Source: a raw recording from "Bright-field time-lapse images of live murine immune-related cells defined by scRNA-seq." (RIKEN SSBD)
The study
The depositors filmed single live mouse cells in bright field, then isolated each with an automated cell picker and assigned its type by single-cell RNA sequencing. One set covers three cell lines (T cell, leukemia, hematopoietic progenitor), the other primary blood CD4+ T, CD8+ T and B cells.

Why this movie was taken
It is one of many recordings in a collection pairing a cell's appearance over time with its sequenced identity; it was not chosen for an event. This cell was assigned to the hematopoietic progenitor line; the lines were imaged as a mixture (inferred from the file name). Single greyscale panel, transmitted light, one focal plane, Nikon Ti2-E inverted microscope, 20x objective. There is no reporter: brightness is optical contrast and depends on focus. 30 frames, 1 min apart, 0 to 29 min. The field is 32 x 32 µm, enlarged 4x (0.08 µm per pixel as shown), with fixed contrast and no frames dropped or averaged. The crop appears re-centred on the cell in each frame (inferred), so travel cannot be read. No treatment or stimulus is recorded; medium, temperature and substrate are unknown.

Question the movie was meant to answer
What do the shape, outline and internal texture of this cell look like over 29 min, and do they change?

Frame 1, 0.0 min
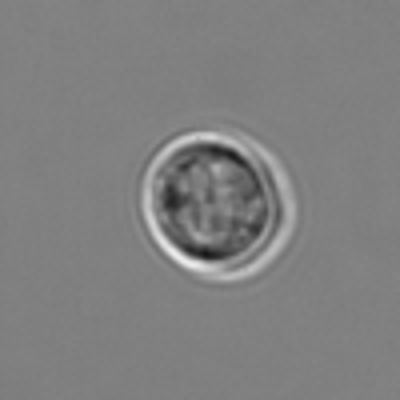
The cell is a mouse hematopoietic progenitor, a blood-forming cell that normally grows loosely attached or in suspension. Without strong adhesion to stretch it, such a cell is rounded by its cortex, a thin actin-myosin layer under the plasma membrane whose tension works against internal pressure. Where the cortex weakens or detaches, pressure can push the membrane out as a bleb; where actin polymerizes, it can push out a thin sheet. The recording asks how stable this outline and the interior are over half an hour without any recorded stimulus, in a cell later identified by sequencing.

At the start the cell is intact, rounded and granular, about 9 to 10 µm across, as a tensed cortex would hold it. A crescent about 1.5 µm deep seems to cap one flank, with an inner arc continuing the body's contour behind it. A broad bleb or a thin lamella could look like this, but so could two displaced pictures of the same cell averaged together. Other cells in this collection show such doubled, faint outlines in frames where the background grain also drops, as averaging would produce. The crescent is therefore not safe evidence of a protrusion. The mottled interior presumably combines nucleus, mitochondria and vesicles, but without a label no clear nuclear border can be assigned.

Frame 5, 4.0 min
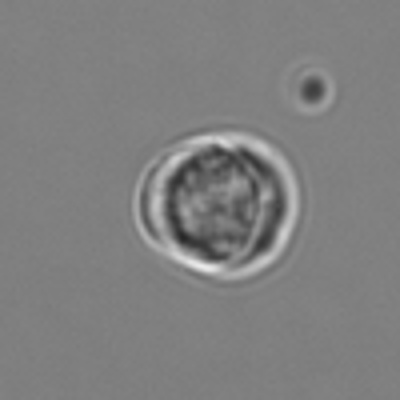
The progenitor stays a compact, rounded cell, and the apparent crescents on its two flanks are probably not outgrowths. From 1 to 4 min the frames resolve into two complete, partly transparent outlines of a cell 8.5 to 10 µm across, displaced by roughly 1.5 to 2 µm. Each outline runs on through the other, so every crescent is bounded outside by one copy and inside by the opposite one. The copies also trade contrast: the edge that was strong at 0 min weakens while the other strengthens, and together they amount to about one full edge.

This is what blending two overlapping camera fields would do to a cell that moved, or was poorly aligned, between exposures; the blending is inferred, since the record does not describe it. A pair of opposite blebs would not make the two edges share contrast this way. Two stacked cells are also unlikely, because the empty background is smoother than a single exposure should be.

The mottled interior is a mixture of the two pictures, so its texture cannot be assigned to organelles moving into a cap. Neither outline shows a furrow.

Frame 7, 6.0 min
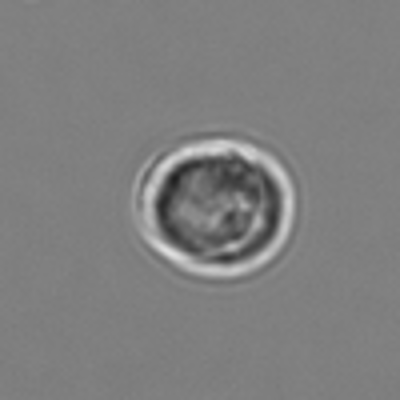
The progenitor keeps its rounded form while one of the two overlapping outlines fades, which can be mistaken for a bulge being drawn in. At 5 min the weaker outline still rims one flank as a crescent about 1.5 µm deep; by 6 min it is a faint sliver about 1 µm deep, with less than half the contrast it had a minute before. The other outline gains contrast over the same minute and now reads as the cell itself, an oval of about 10 by 8.7 µm.

In other cells a bleb retracts over a minute or two as a rebuilt cortex contracts [PMC4632591], so the timing alone would fit retraction. A retracting bleb should shorten, however, whereas this edge mainly dims along its whole arc, and its inner continuation still crosses the cell. A changing mixture of two pictures explains that better.

Both outlines shift slightly around each other and the granules differ between the two minutes, so the cell may also have turned between exposures. There is still no furrow.

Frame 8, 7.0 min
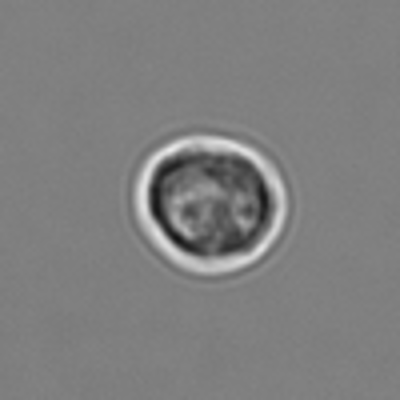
The progenitor now shows a single rounded outline, an oval of about 10 by 8.5 µm held in by its cortex. The crescents and the inner arc are gone together within a minute. Their joint loss, without a collapse of the body or a burst of material, fits the second picture dropping out or falling into register, and it argues against two blebs retracting at once on opposite flanks. The dominant outline already measured about 10 by 8.7 µm at 6 min, so the cell itself hardly changed size.

The interior can be read more directly, though a weak second copy may still be mixed in. Two dark spots, each roughly 1 µm across and bordered by lighter material, lie on opposite sides; they could be nucleoli or vesicles. They cannot be matched to the earlier texture, which was a mixture, so its change gives no firm evidence of rolling. The intact outline, still without a furrow, argues against lysis or division.

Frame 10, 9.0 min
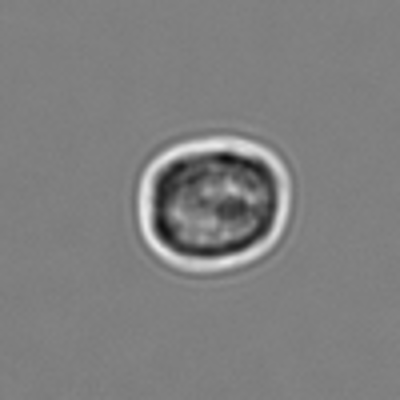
The progenitor keeps a compact, bleb-free outline while small stretches of its surface and its whole interior go on rearranging. Its body becomes rounder by 8 min, about 9.5 by 9.2 µm, with slight corners and a shallow dent in one flank where the dark border is interrupted. By 9 min that flank is smooth again and the cell lengthens to a blunt oval of roughly 10.4 by 8.6 µm at nearly the same projected area. Cortical tension, probably from myosin pulling on actin, could smooth such an irregularity and redistribute the surface within a minute, but a small turn of a lumpy cell would look the same.

Inside, the two spots seen at 7 min cannot be followed with confidence. At 9 min one dark body, about 2 µm across, lies off-centre; it could be a nucleolus, a vesicle or overlapping organelles now in focus. The interior at 8 min resembles that at 9 min best after a turn of about 25 to 30 degrees, so in-plane turning probably contributes, though organelle movement or a focus shift could too.

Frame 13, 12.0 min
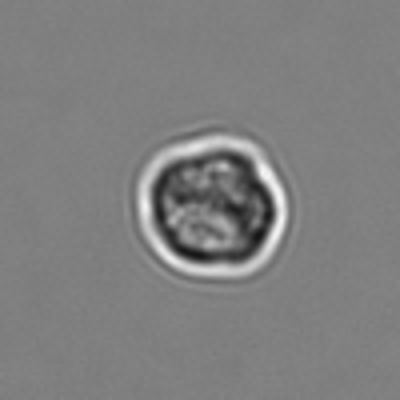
The progenitor is deforming its surface again, through small, short-lived bumps. By 10 min a pointed protrusion about 1 µm high stands on one flank, with a dark spot at its base, and the rest of the outline turns angular. A faint second contour outside the opposite flank at 10 min is probably another weak blended copy of the cell, not a membrane sheet. By 11 min a broad, rounded shoulder bounded by a shallow notch occupies the bumped flank, with faint arcs inside it. By 12 min the cell has a low lobe between two shallow dents.

Uneven cortical tension would explain this: weaker patches yield to internal pressure while neighbouring stretches contract. Small blebs or actin-driven ruffles are both possible, and rolling could carry existing bumps into profile.

The dark body seen at 9 min cannot be traced securely. An irregular dark band crosses the cell obliquely at 11 min and more transversely at 12 min, consistent with a turn of roughly 30 degrees; it could be a nuclear fold or overlapping organelles. The dents do not align with its ends, so they give no evidence of a division furrow.

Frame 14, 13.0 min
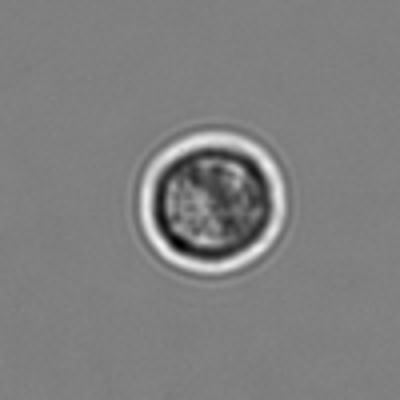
The progenitor has smoothed out its surface irregularities within a minute and is now nearly circular, about 9.5 by 9.2 µm. The low lobe and the dents beside it at 12 min are gone, replaced by an almost even border with only slight flattening. Because the overall size barely changes, the cell most likely redistributed its surface rather than losing much volume. In other rounded cells, myosin contracting a rebuilt actin cortex can pull in small blebs this fast, and that probably happens here. Rolling could instead have turned the lobe out of profile.

The interior changes too: the sharp, patchy texture becomes finer and lower in contrast, and a diffuse dark zone now runs obliquely between paler granular regions. It may be the same band turned again, but its identity is not secure. A small focus shift could soften both texture and outline, so organelle rearrangement cannot be separated from it. The band's lack of any matching furrow still argues against division.

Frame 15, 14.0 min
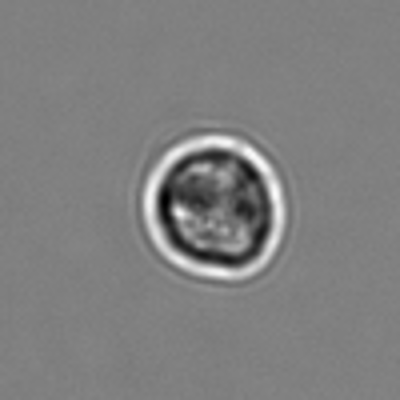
The progenitor loses its near-circular symmetry within a minute, so the smooth state at 13 min was only a pause. One end now forms a low, blunt corner between flattened flanks, and the body becomes a slightly skewed oval of roughly 9.8 by 9 µm. With overall size nearly unchanged, local differences in cortical tension probably redistribute the surface. The corner has no clear cap or inner arc, and granular cytoplasm reaches close to its membrane, so this looks more like bending of the whole contour than a fresh large bleb. Rolling of a lumpy cell could also bring the corner into profile.

Inside, the oblique dark zone is replaced by a diffuse patch about 3 µm across and a separate spot about 1.5 µm wide near the opposite flank, with finely granular cytoplasm beside them. Such a complete change favours turning, with refocusing possible because contrast has sharpened. The two dark areas cannot be identified as separated chromosomes, and there is no furrow between them.

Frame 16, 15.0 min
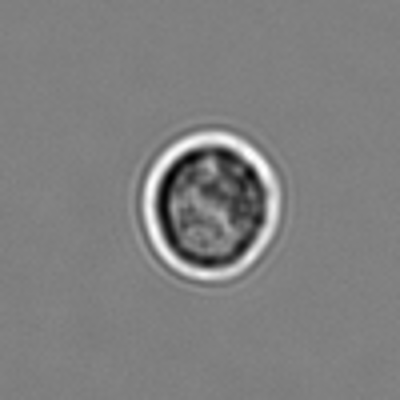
The progenitor rounds off one blunt corner within a minute while a shallower one appears about a quarter-turn around the cell. It keeps about the same size, roughly 9.8 by 9 µm, so the change is probably a redistribution of surface: cortex tightens over the old corner and gives slightly at the new one. There the dark border is thinner and broken, and the neighbouring flanks are flattened, but no clear cap lies beneath it, so a fresh large bleb is unlikely.

A simple turn in the focal plane does not fit, because the finely granular cytoplasm stays on the same side while the corner changes place. Tumbling out of the plane remains possible. This weakens my preference for rolling as the sole cause.

The two dark areas give way to a smaller central patch and a cluster of dark granules behind the new corner. Softer internal contrast may partly reflect focus. Their rapid loss gives no support to separating chromosomes.

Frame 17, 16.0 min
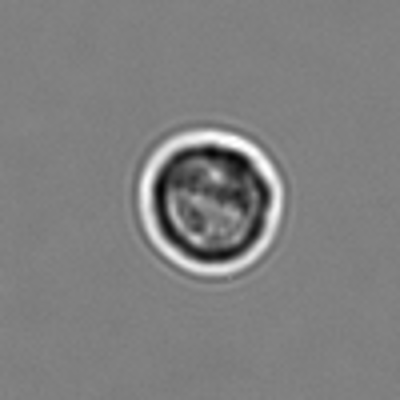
The progenitor keeps the same surface corner for a second minute and sharpens it, while the rest of its body rounds up from about 9.8 by 9 µm to 9.5 by 9.3 µm. The corner is now a small point, well under 1 µm high, with a shallow notch beside it. The dark border that was thin and broken there is continuous again. This could be cortex rebuilding beneath a local bulge while tension rounds the remaining surface, but the border is thicker around most of the cell, so a focus shift probably contributes.

Inside, the central patch and the granules behind the corner give way to an oblique dark band ending near the corner, while paler granular cytoplasm stays on the same side as before. That partial continuity, with the corner fixed in place, argues against a large tumble this minute and favours local remodelling with modest tilt or organelle movement. The band resembles the one at 13 min but cannot be traced to it, and the notch is one-sided, so there is no division furrow.

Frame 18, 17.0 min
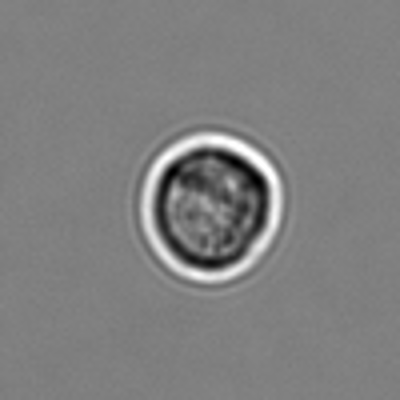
The progenitor flattens its small point into a broad, low shoulder, about 5 µm along the membrane, between a straightened flank and a shallow dent. Cortical tension has probably spread a narrow deformation over a wider stretch: no clear cap or inner arc marks a fresh bleb, and the body only goes from about 9.5 by 9.3 µm to 9.8 by 9.2 µm.

For once, parts of the interior can be tentatively followed. The dark band, the pale spot beside it and a fainter dark patch on the other side of the band keep their arrangement, and all seem to turn the same way by about 10 to 30 degrees. The notch shifts in that sense too, if it is the same dent. A modest turn in the focal plane therefore probably contributes, but the shoulder's other edge lies the opposite way, so turning alone cannot explain the broadening.

The band now bends into scattered dark granules along the shoulder, suggesting some organelle movement or tilt. The dent remains one-sided, with no division furrow.

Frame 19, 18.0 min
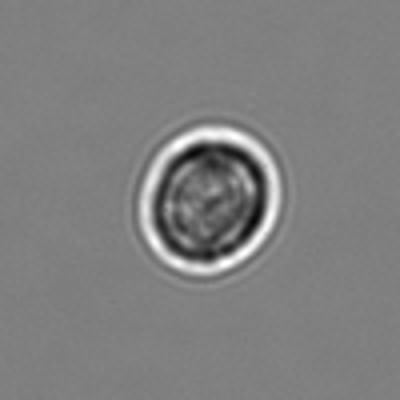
The progenitor smooths away its low shoulder and dent within a minute and becomes a regular oval of roughly 10 by 8.8 µm. Its overall size barely changes, so cortical tension has probably redistributed the surface again. Only a tiny notch remains, well under 0.5 µm deep, about an eighth of a turn around the cell from the former dent. It could be the same dent carried there by rotation, or a new one.

Inside, the bent band and scattered granules are gone. Pale arcs now partly surround a fine-textured central region about 5.5 by 7 µm, with a short dark streak near its middle. This is a plausible size and place for a nucleus with a nucleolus. However, the arcs run parallel to the cell edge, and internal contrast is lower, so refocusing or an optical fringe could produce the same pattern. A turn combined with tilt may contribute, but no internal structure can be followed securely. The notch has no partner opposite, so there is still no division furrow.

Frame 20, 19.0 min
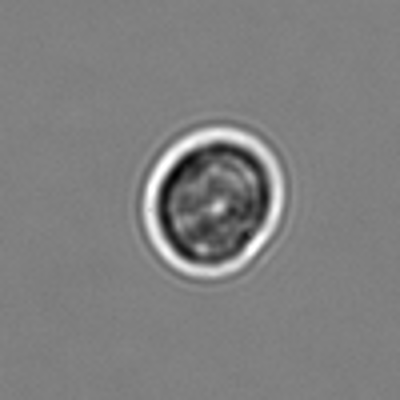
The progenitor yields along one flank again: a stretch about 3 to 4 µm long is flattened and slightly indented, while the rest of the cell stays smoothly rounded. At roughly 9.8 by 8.9 µm, its size is essentially unchanged. The dark border thins there and a small dark granule, under 1 µm, sits at its inner edge. Locally stronger cortical contraction, or a retracted bump, could flatten the membrane this way. The tiny notch from 18 min is gone from its old place, about an eighth of a turn away. It may have been carried round and widened, but the pale arcs on the neighbouring flank stay nearly in place, so simple in-plane rotation fits poorly.

Inside, the arcs on the other side are lost and a bright spot about 1 µm across, perhaps a vesicle or granule, appears near the centre among dark patches. The outlined region I suggested as a nucleus does not persist, which weakens that reading; tilt or refocusing could explain the change. The opposite flank remains convex, so there is no furrow.

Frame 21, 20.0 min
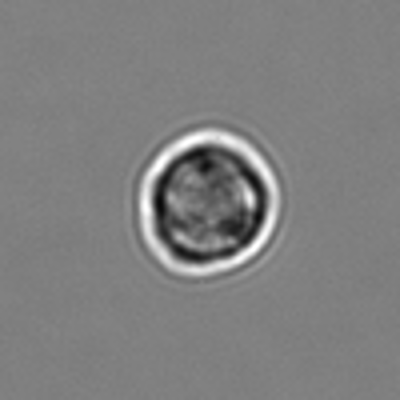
The progenitor fills out its indented flank within a minute and spreads the irregularity around its surface, becoming a blunt polygon of nearly unchanged size, roughly 9.6 by 9.2 µm. The former dent is now a gently convex edge with a continuous dark border, while flattened stretches meet at low corners elsewhere and a very shallow dent appears on another flank. Patches of cortex probably tightened and relaxed at several places together; no clear cap marks a large bleb. Tumbling could instead bring a different profile into view.

Inside, the central bright spot is gone, and pale crescents border a fine-textured region about 6 µm across, much as at 18 min. Its return modestly revives the nuclear reading, but the crescents again follow the cell edge, so an optical fringe remains possible. A dark spot about 1 µm wide lies under one corner, over a third of a turn from the earlier granule, and cannot be matched to it. No paired indentation suggests a division furrow.

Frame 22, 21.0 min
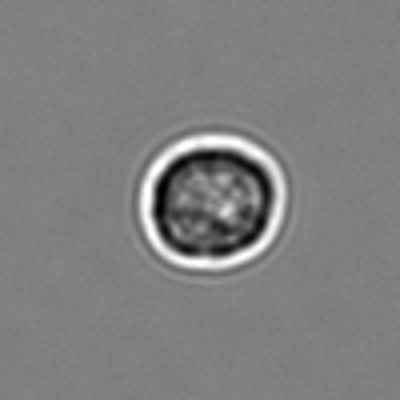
The progenitor rounds off its low corners within a minute and becomes a smooth, blunt oval of about 9.8 by 8.7 µm, now longest roughly an eighth of a turn away from its previous slight elongation. Cortical tension has probably evened out the uneven patches, but tumbling could show a different profile, and the thicker dark border suggests some refocusing. One flank stays slightly flattened. A narrow break in the border elsewhere has no dent or bulge, so it marks neither a bleb nor a furrow.

Inside, a bright spot about 1 µm across reappears off-centre, perhaps the vesicle or granule seen at 19 min returning to focus. The two dark patches seen at 20 min give way to an irregular band on the same side of the cell, which fits modest tilt or organelle movement better than a complete turnover. The fine-textured region breaks into coarse mottling and its crescents mostly fade, again weakening the nuclear reading.

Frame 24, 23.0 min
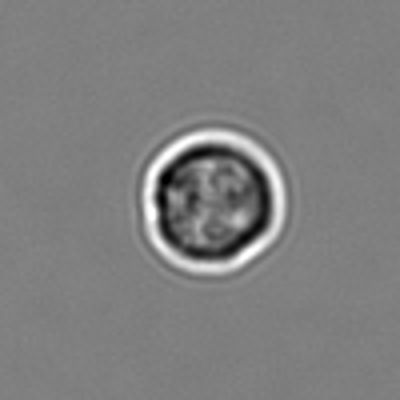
The progenitor leaves its smooth oval for another round of surface bending, then mostly rounds up, as cortical tension again probably shifts unevenly around a body of constant size. At 22 min one flank is shallowly dented between a raised end and a blunt shoulder with a thinner dark border, and the opposite side tapers to a rounded corner. No clear cap marks a large bleb. By 23 min that dent and the corner are gone, and the cell is nearly circular at about 9.4 µm, except for a flattened, slightly indented stretch and a small notch elsewhere.

Between 21 and 22 min the bright spot and the dark band beside it keep their arrangement and shift together by about 40 degrees, good evidence that the cell turned in the focal plane. A minute later a bright spot and a dark thickening of the border lie about an eighth of a turn back the other way, but the rest of the interior does not follow and the spot has moved outward. Tilt, organelle movement or local remodelling fits that second change better than a simple turn. The two new indentations lie about a third of a turn apart, and the dark patches flanking the paler centre have no clear identity, so there is no evidence of division.

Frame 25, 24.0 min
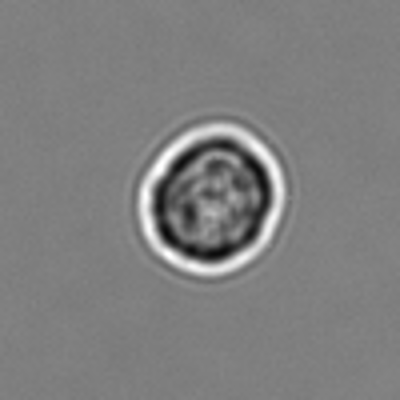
The progenitor bends its surface again and may also turn a little. Its near-circular outline of about 9.4 µm becomes a blunt oval of roughly 10 by 9 µm. The flattened stretch and three dark patches around the interior have possible counterparts displaced in the same sense around the cell by about 20 to 40 degrees, and a dimmer pale patch could be the former bright spot. The overall texture matches poorly even after such a turn, so this is weaker evidence than the joint shift of spot and band between 21 and 22 min.

Turning does not explain everything: a new step-like notch appears on another flank, where the earlier notch would have to move the opposite way. Local cortical contraction beside a slightly bulging patch could produce it, or tilt could bring it into profile. No clear cap marks a large bleb.

The notch and the displaced flattening now lie nearly opposite each other, but both are shallow, under about 0.5 µm, and no continuous dark band joins them. Their separate histories make an early division furrow unlikely; deepening on both sides would reopen that question.

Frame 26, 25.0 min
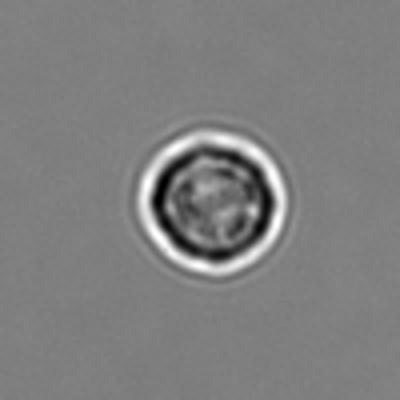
The progenitor smooths away both opposing indentations within a minute, and its oval of roughly 10 by 9 µm becomes a nearly circular, slightly polygonal body of about 9.7 by 9.4 µm. Their loss makes the early furrow left open at 24 min still less likely. Cortical tension has probably evened out these dips while yielding slightly elsewhere: low corners remain at two nearly opposite ends and on one flank, none with a clear cap or inner arc.

Inside, two neighbouring dark patches and the pale spot beside them have plausible counterparts displaced in the same sense by about 15 to 25 degrees, so modest turning may contribute. The new corners do not fit that turn alone, and the strong dark patch on the opposite side is replaced by weaker ones, suggesting tilt, remodelling or refocusing.

A fine-textured centre about 5 µm across now lies among peripheral dark patches. It could be nucleus, but the pale rim around it parallels the cell edge and may again be optical.

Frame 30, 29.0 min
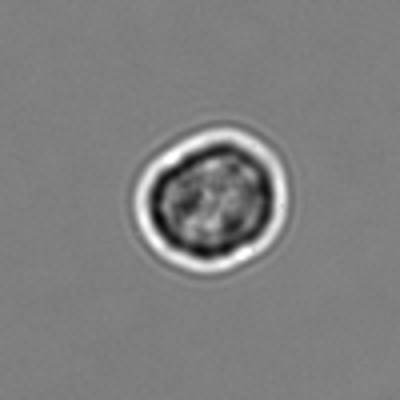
The progenitor keeps reshaping its cortex to the end without visibly changing size. At 26 min a sharp notch, about 0.5 µm deep, forms on one flank beside a bulging shoulder, with dark material at its base. By 27 min it has smoothed into an oval, leaving a dark thickening there. Low corners and shallow dents return at 28 min, and at 29 min the cell is a blunt oval of roughly 10.2 by 8.8 µm.

A pale spot near the notch keeps its place from 25 to 27 min, and the interior as a whole turns by little more than 10 degrees between 26 and 28 min while the notch forms and vanishes. That favours local contraction and yielding of actin-myosin cortex over rolling here; in other cells, too, local differences in cortical tension deform the surface [PMC6080608]. From 28 to 29 min the dark patches instead seem to shift together by about 20 degrees, so turning probably adds to the last change of outline. Tilt and focus still affect the texture.

Two shallow dents finish nearly opposite, but no dark band joins them and the 24-min pair vanished within a minute, so a furrow is unlikely though untestable.

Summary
A loosely attached hematopoietic progenitor is normally rounded by its actin-myosin cortex, whose tension balances internal pressure. Local differences in that tension can bend or bulge the surface [PMC6080608]. This cell behaved consistently with that, although no molecule was labelled.

From 0 to 6 min the cell appears twice, as two overlapping outlines displaced by about 1 to 2 µm. What look like caps on its flanks are probably the uncovered edges of these copies, not blebs: the two edges share contrast, one fading as the other strengthens, and the background is smoother, as if two exposures were averaged. From 7 min a single rounded outline dominates. From 10 min the surface formed small bumps, corners and dents, mostly lasting one to three minutes, with smoother pauses at 13, 18 and 21 min. Body size stayed near 9–10 µm, with a projected area of about 66–72 µm² from 7 min on.

The interior rearranged repeatedly. In-plane turning probably contributed, most clearly by about 40 degrees between 21 and 22 min, and by about 40 degrees at 13 min, 25 degrees at 17 min and 20 degrees at 29 min; tilt and focus also changed the texture. No division furrow or lysis was seen, and the cell was still bending its surface at 29 min.

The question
The cell is a compact, rounded body with coarse, granular texture, and its outline and interior change while its projected size stays nearly constant. The movie answers this clearly for the outline from 7 min on: the lobe and dents at 12 min, the near-circular form at 16 min with one small corner, the smooth oval at 21 min, the notch at 26 min and the shallow dents at 29 min. It does not answer it for the first 6 min, when doubling mixes two pictures. It answers only partly for texture, because one focal plane cannot separate organelle movement from tilt or refocusing, and no nucleus could be identified reliably. It cannot establish the cause, or which features distinguish this cell type.

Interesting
1. The apparent large caps occur only while the cell is doubled. Confidence that they are not blebs is high: the background grain and the shared edge contrast both fit averaging, and other recordings in the collection show doubled outlines when their grain drops. That overlapping camera fields were blended is an inference; the original unblended images would settle it, and would show how far the cell moved between exposures.

2. A corner stays in place from 15 to 16 min and broadens by 17 min, while other dents vanish within a minute; the notch at 26 min also comes and goes while the interior hardly turns. Cortical weak spots may persist locally. Confidence is moderate that some remodelling is local, but low about mechanism. Faster imaging of actin and myosin, with myosin or Arp2/3 inhibition, would separate blebs from actin-driven ruffles.

3. The turns do not add up to steady rolling: the interior seems to turn one way by 13 min, back by 14 min, and in either sense later. The cell may be tethered at a small contact and sway, or be jostled by the medium. Confidence is low, because unrelated frames sometimes align almost as well. A nuclear label in 3D, with interference reflection imaging of substrate contact, would decide.

